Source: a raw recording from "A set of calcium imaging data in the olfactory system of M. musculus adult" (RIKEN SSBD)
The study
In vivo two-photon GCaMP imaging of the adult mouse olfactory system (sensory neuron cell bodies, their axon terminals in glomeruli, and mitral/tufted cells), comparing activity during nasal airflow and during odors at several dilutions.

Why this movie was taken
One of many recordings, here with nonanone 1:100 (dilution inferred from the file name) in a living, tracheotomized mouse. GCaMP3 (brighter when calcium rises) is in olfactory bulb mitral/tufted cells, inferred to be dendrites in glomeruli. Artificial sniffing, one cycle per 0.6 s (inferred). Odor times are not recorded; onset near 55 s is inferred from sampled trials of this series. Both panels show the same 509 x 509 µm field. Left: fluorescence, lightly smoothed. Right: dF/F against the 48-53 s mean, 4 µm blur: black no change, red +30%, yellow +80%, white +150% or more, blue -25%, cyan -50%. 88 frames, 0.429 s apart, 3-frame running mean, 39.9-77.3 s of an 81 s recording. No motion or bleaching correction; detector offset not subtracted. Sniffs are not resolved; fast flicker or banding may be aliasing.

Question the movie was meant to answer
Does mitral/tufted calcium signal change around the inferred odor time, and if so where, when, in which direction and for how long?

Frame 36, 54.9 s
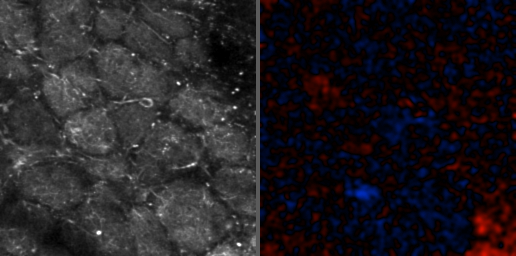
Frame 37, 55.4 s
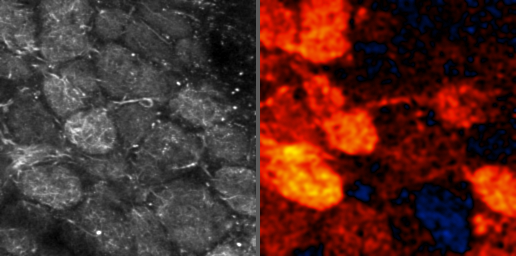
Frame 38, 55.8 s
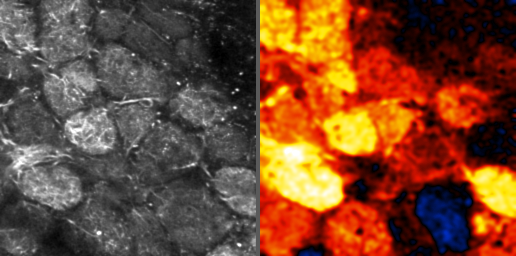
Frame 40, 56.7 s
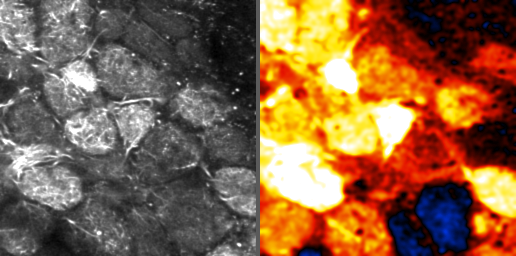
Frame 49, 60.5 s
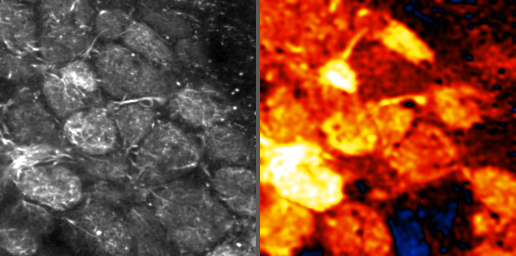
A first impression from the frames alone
Two separated late starters become among the strongest responders, so latency and strength are decoupled. At 55.4 s the wedge and small compartment are almost silent while several others are up by 25-60%. One frame later both are rising, and by 56.7 s both reach at least 150%, above most earlier starters. Stronger sensory drive usually gives shorter latency, so a late, steep and saturating rise is unexpected. The wedge and its early round neighbour lie on the same scan lines, so raster timing does not explain the lag there. The two late sites then diverge: the wedge falls to about 60% by 60.5 s, while the small compartment stays above 100% for much longer. A threshold or regenerative step, such as mutual excitation of sister cells triggered by the second sniff, could start them, with different adaptation afterwards. This is inference.

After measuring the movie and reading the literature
Late-starting glomeruli keep a different sniff phase
In a mouse smelling nonanone, two patches of the olfactory bulb start a fraction of a second after most of the others measured yet end among the strongest, in 3 of 3 recordings of one field, and throughout the odor they also rise and fall about half a sniff out of step with the early patches.

Each glomerulus collects the axons of one receptor type, and the mitral and tufted cells imaged here send its output onward. The first reader saw a wedge-shaped glomerulus and a small bright compartment stay dark while neighbours lit up with nonanone, then overtake most of them.

That is real, in 3 of 3 recordings of this one field. At 55.4 s the two were up 10% and 3%, against 39-79% in the five early sites compared; about 1.3 s later they stood at 193% and at least 272%. The frames are three-frame averages, but undoing the average keeps the order. Scan order is not the cause. The wedge is third in strength, not clearly above the right-edge glomerulus, and a third late site is weak. In 12 glomeruli lateness did not predict strength (rho -0.03 to -0.32, not significant), which is weak evidence; small blocks show a slight tendency for earlier to be stronger.

The suggested cause was a self-reinforcing step set off by the second sniff. A better fit is timing within the sniff. Sniffs every 0.6 s should appear in this slow scan as a 0.66 Hz ripple, and the best fit is 0.660-0.665 Hz in all three recordings. During odor the three late glomeruli sit 0.33-0.38 s from the early round one in 9 of 9 measurements; the other nine, including that reference, stay within 0.16 s. Unrelated frequencies give no repeatable map. Onset fits exclude a full 0.6 s delay in two of three recordings; in the main one it is only disfavoured.

Several results limit this. No sniff trace or odor time exists, so the 0.6 s period is assumed, and a lag of 0.34 s cannot be told from a lead of 0.26 s; in the lead case the next inhalation really would start the response. An inverted ripple would look similar. In one recording the wedge's onset lag fits as 0.17-0.24 s for fast rises, shorter than its phase. Before odor the three sites do not share a phase, so it is not a fixed property of these glomeruli. I hold the sniff-phase explanation at about 70%. Whether slow sensory input, inhibition or cell type sets the phase is untested, and a steeper rise cannot be resolved.

The nearest paper opened, PMC6768483, already shows that amplitude does not predict timing in dorsal sensory glomeruli; PMC8059884 shows mitral/tufted calcium timing following glutamate input; PMC12236928 reports that stronger is earlier on average. The probable source paper, on phase coding, could not be read. What remains is a clean, repeatable example of a known kind.

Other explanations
1. A second-sniff threshold or regenerative start at the same phase: about 7%. It predicts a 0.6 s delay, excluded in 2 of 3 trials under the onset model, not strictly in the main movie; and it does not predict the lasting phase offset (9 of 9).
2. The late sites lead by 0.26 s and miss a partial first odor cycle: about 15%. Phase cannot tell lag from lead; odor time relative to sniff is unknown. Here a second inhalation would start the response, though at another phase.
3. The late sites carry an inverted ripple (sniff-locked inhibition on sustained excitation): about 8%, included for the phase offset only; it does not by itself explain the late start.
4. Artefact of raster, averaging, clipping or movement: <3% for the late start (tests). Clipping does distort the small site's size and decay.
Separately, for what sets the phase: slower sensory input, bulb inhibition, or cell type cannot be separated here. PMC8059884 shows calcium latency following glutamate input, which favours input, but in other preparations.

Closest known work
Nearest opened: PMC6768483, mouse dorsal-bulb sensory glomeruli, where time to 90% of peak was not predictable from response amplitude. Same: timing not set by strength. Differs: sensory axons and first sniff; here mitral/tufted signal and a sniff-phase offset. It cites Spors et al. 2006 for the same point (PMC6674558, tried, not in the open collection).
PMC12236928 (opened): on average stronger glomeruli respond earlier; our two sites go against that trend.
PMC8059884 (opened): glomerulus-specific glutamate latency, matched by mitral/tufted calcium (rho 0.80).
PMC6597857 (opened): diverse latency under artificial inhalation.
PMC6397951 (opened): glomerulus-specific latency within about 150 ms in juxtaglomerular cells.
PMC6325545 (opened): mitral/tufted latency varies with sniff duration.
PMC10957668 (opened): mitral and tufted cells fire at different respiratory phases.
What is left as new: only this instance, strong glomeruli about half a sniff from the early group.

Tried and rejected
Rejected as causes of the late start: scan order, drift and repeated frames, and one-trial chance. The 3-frame mean could blur or shift onset by a frame but acts equally on all sites; differencing and forward-model fits keep the order. 'Steeper' and 'saturating' cannot be tested (early sites also rise within one frame; the small site clips). A phase fixed before odor was checked and not found. Pre-odor phase maps are weaker (agreement 0.43-0.59 at 0.66 Hz). The absolute clock of the round site shifts by 0.07-0.09 s from baseline to odor in all 3 trials; extrapolation error could do this, so it is not used. A full-field statement about intermediate phases was dropped: oval and bottom sit at 0.13-0.16 s, so the early group is itself spread.

